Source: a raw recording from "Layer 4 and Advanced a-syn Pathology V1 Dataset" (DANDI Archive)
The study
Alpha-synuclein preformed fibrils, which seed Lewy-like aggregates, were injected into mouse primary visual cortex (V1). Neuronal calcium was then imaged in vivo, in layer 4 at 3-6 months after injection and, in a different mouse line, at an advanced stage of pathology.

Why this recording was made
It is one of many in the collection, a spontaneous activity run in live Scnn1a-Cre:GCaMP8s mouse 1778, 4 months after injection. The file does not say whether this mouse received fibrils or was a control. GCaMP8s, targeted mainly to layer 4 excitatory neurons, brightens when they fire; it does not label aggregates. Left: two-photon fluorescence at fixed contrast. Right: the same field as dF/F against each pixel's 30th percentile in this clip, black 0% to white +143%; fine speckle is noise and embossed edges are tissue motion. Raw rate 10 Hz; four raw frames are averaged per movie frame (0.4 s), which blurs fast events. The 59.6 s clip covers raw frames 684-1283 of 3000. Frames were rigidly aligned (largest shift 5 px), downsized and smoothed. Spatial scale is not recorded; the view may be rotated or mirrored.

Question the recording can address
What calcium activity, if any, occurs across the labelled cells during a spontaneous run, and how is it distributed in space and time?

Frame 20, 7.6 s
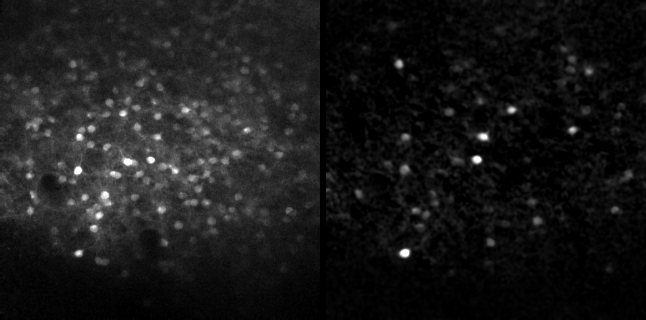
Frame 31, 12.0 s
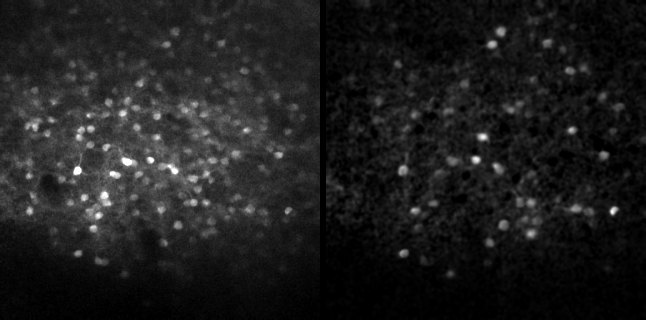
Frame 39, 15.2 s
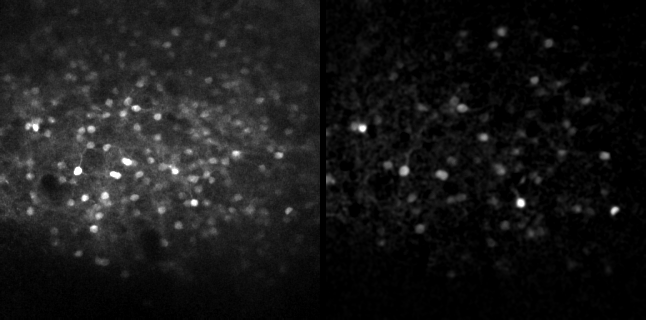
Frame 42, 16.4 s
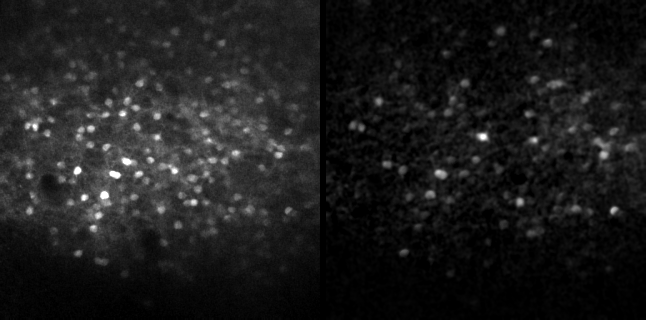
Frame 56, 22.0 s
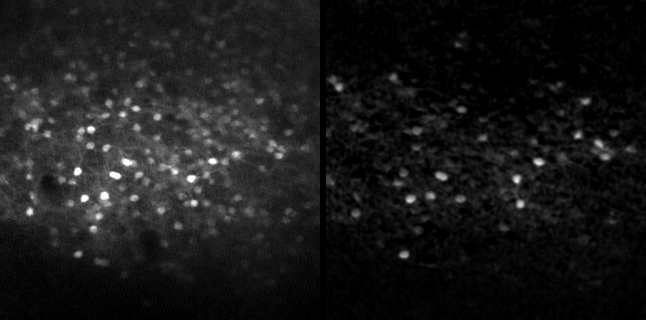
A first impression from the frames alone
Several dark spots in the diffuse signal are identifiable neurons that are strongly active at other times, and the set of dark spots changes between episodes. Seen: one spot that is dark at 12.0, 13.6, 16.4 and 20.4 s lies where a mid-population leader switches on by 22.0 s. A spot dark at 11.6-12.0 s coincides with a central cell that is bright at 53.6-59.6 s. One of the two persistent leaders of 0-12 s is a dark spot at 27.2 and 30.4 s. Another spot dark at 27.2-28.4 s is bright at 1.6 and 56-57.6 s. A cell active at 4.8-10 s becomes a dark spot at 13.6 and 26.4-27.6 s. Inference: many gaps are therefore not vessels or unlabelled cells, but labelled neurons that do not join an episode, through missing drive, inhibition or adaptation. The different dark sets at 12 and 27 s also argue against every haze being the same focus displacement. Caveat: a cell active for much of the clip has a raised 30th-percentile baseline, so its silence can be displayed as black, and a bright static soma dilutes haze.

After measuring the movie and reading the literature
Dark spots are idle neurons in background glow
Most black dots in the background glow of this mouse visual cortex movie are labelled neurons in a quiet spell, drawn black because the display's reference level was raised by their own activity and because a bright resting cell gains little, in percent, from added glow; nothing measured shows that they are actively silenced.

Two things first go against a simple reading. The contamination weight between background and soma is unknown, so true suppression cannot be tested decisively here; and changing the baseline removes the blackness, but not the relative dimness, of these cells.

The observation stands. Cell-sized black dots lie in the diffuse brightening, and 44 of 51 strictly detected ones lie on labelled somata, against 12-16% at random. The named leaders and the cell active at 5-10 s are indeed dark in other episodes. The sets at 12 and 27 s share no cell. Thus most of these gaps are labelled neurons in a quiet spell. That they are 'strongly active at other times' is true of 72%, but also of 64% of all cells.

What the black means is more ordinary. Each pixel is divided by its own 30th percentile over this 60 s excerpt. The leader from 22 s is drawn black at 12 s although it is 24% above its quietest level. Of 1197 cell-episodes, 82 are dark with the 30th percentile and 5 with the 5th. The excerpt matters too: baselines from the first or second half give 146 or 91 dark cell-episodes, sharing 64 and 65 with the original 82. Averaging four raw frames cannot create slow dark spots (inference); saturation does create some pinholes.

Yet 66 of the 82 stay more than 8 percentage points below their surround on the lower baseline, and 52 rise by fewer counts than the ring. Bright resting somata dilute the haze (resting soma/ring 2.17 against 1.65), and an inactive soma should share only part of it; both are expected of an idle cell, and neither shows inhibition.

Time-shifting each cell gives at least as many dark cells in main at all weights (82 against 139-311), so no special exclusion is needed there. In other movies the result depends on weight: two show an excess of barely rising cells at weight 1.0. Dark cells also recur above chance in two of five movies at all weights and in two more at lower weights. Turnover at chance is therefore a statement about this movie only, and turnover does not exclude focus change.

Cell B at 27 s truly reaches its low point as its surround brightens, but this follows a long bout.

Seen: identity, quiet state and baseline dependence. Untested: drive, inhibition, adaptation. V1 neuropil outlasting or exceeding somatic activity in reliability is already reported (PMC5519560). The record is silent, no source paper was found, and the mouse's fibril status is unknown, so pathology is not addressed.

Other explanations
(a) Active suppression in haze, about 7%. For: cell B below p5; 16 of 82 rising less than half the ring; the excesses at weight 1.0 in other movies. Against: no excess in main at any weight; 2 of 82 below p5. A test needs a known neuropil weight, the raw 300 s run and electrical or inhibitory-cell recording; it could not be run.
(b) Static dilution with no raised baseline: a necessary part but not enough for black at high weights. Constant-soma simulation gives 68, 15 and 1 dark cell-episodes at weights 0.5, 0.7, 1.0, against 82, so at 0.5 it could nearly match the count, though not shown to be the same cells.
(c) z drift or focus, about 10% as a main contributor. Against: structure excluding active cells correlates 0.96-0.99 all through. For: lowest after about 52 s, quiet-cell pattern drifts slowly (lag-1 0.45), sharpness against haze rho -0.31. Haze maps differ (13.6 against 27.6 s r 0.22) but adjacent ones resemble each other (27.6 against 34.8 s r 0.75). Changing dark sets do not by themselves exclude focus change.
(d) Vessels or unlabelled cells: not for 44 of 51 strict spots; possible for 7.
(e) Adaptation after a bout: reader's test (time since last bout) not run; 60 s is too short for it.

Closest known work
Nearest: PMC5519560 (V1 neuropil; passages opened). Same - V1 neuropil responses are stronger and more reliable than adjacent somata, so quiet somata in active neuropil are expected. Differs - layer 2/3, gratings, no dark-spot description. Left as new: only that the percentile display draws such layer 4 somata black.
PMC5823956 (FISSA; passages opened): out-of-focus neuropil adds to somata; negative transients there come from subtraction; f0 is a 5th percentile.
PMC5955878 (stargazer V1; passages opened): cell participation varies by episode, but in seizures with real suppression.
PMC8643497 (fibril model, S1 layer 2/3; passages opened): 8th percentile baseline with neuropil correction; different area and question.

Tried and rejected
First draft claimed that the reader's refutation was met in nearly all cells; withdrawn after a check (66 of 82 stay >8 points below ring on p5). First draft also said independence held in all movies; withdrawn (recurrence in 2-4 of 5). Flanking-trough comparison: confounded by decay and selection. Enrichment for active cells: 0.72 against shift null 0.66-0.79, uninformative. Quiet-cell slope 1.0-1.23 rejected as a contamination weight because it contains co-activity. The finding that cells are less often in their lowest fifth during haze (10.0% against 22.5%) was computed at weight 0.7 only and would be inflated by under-correction.

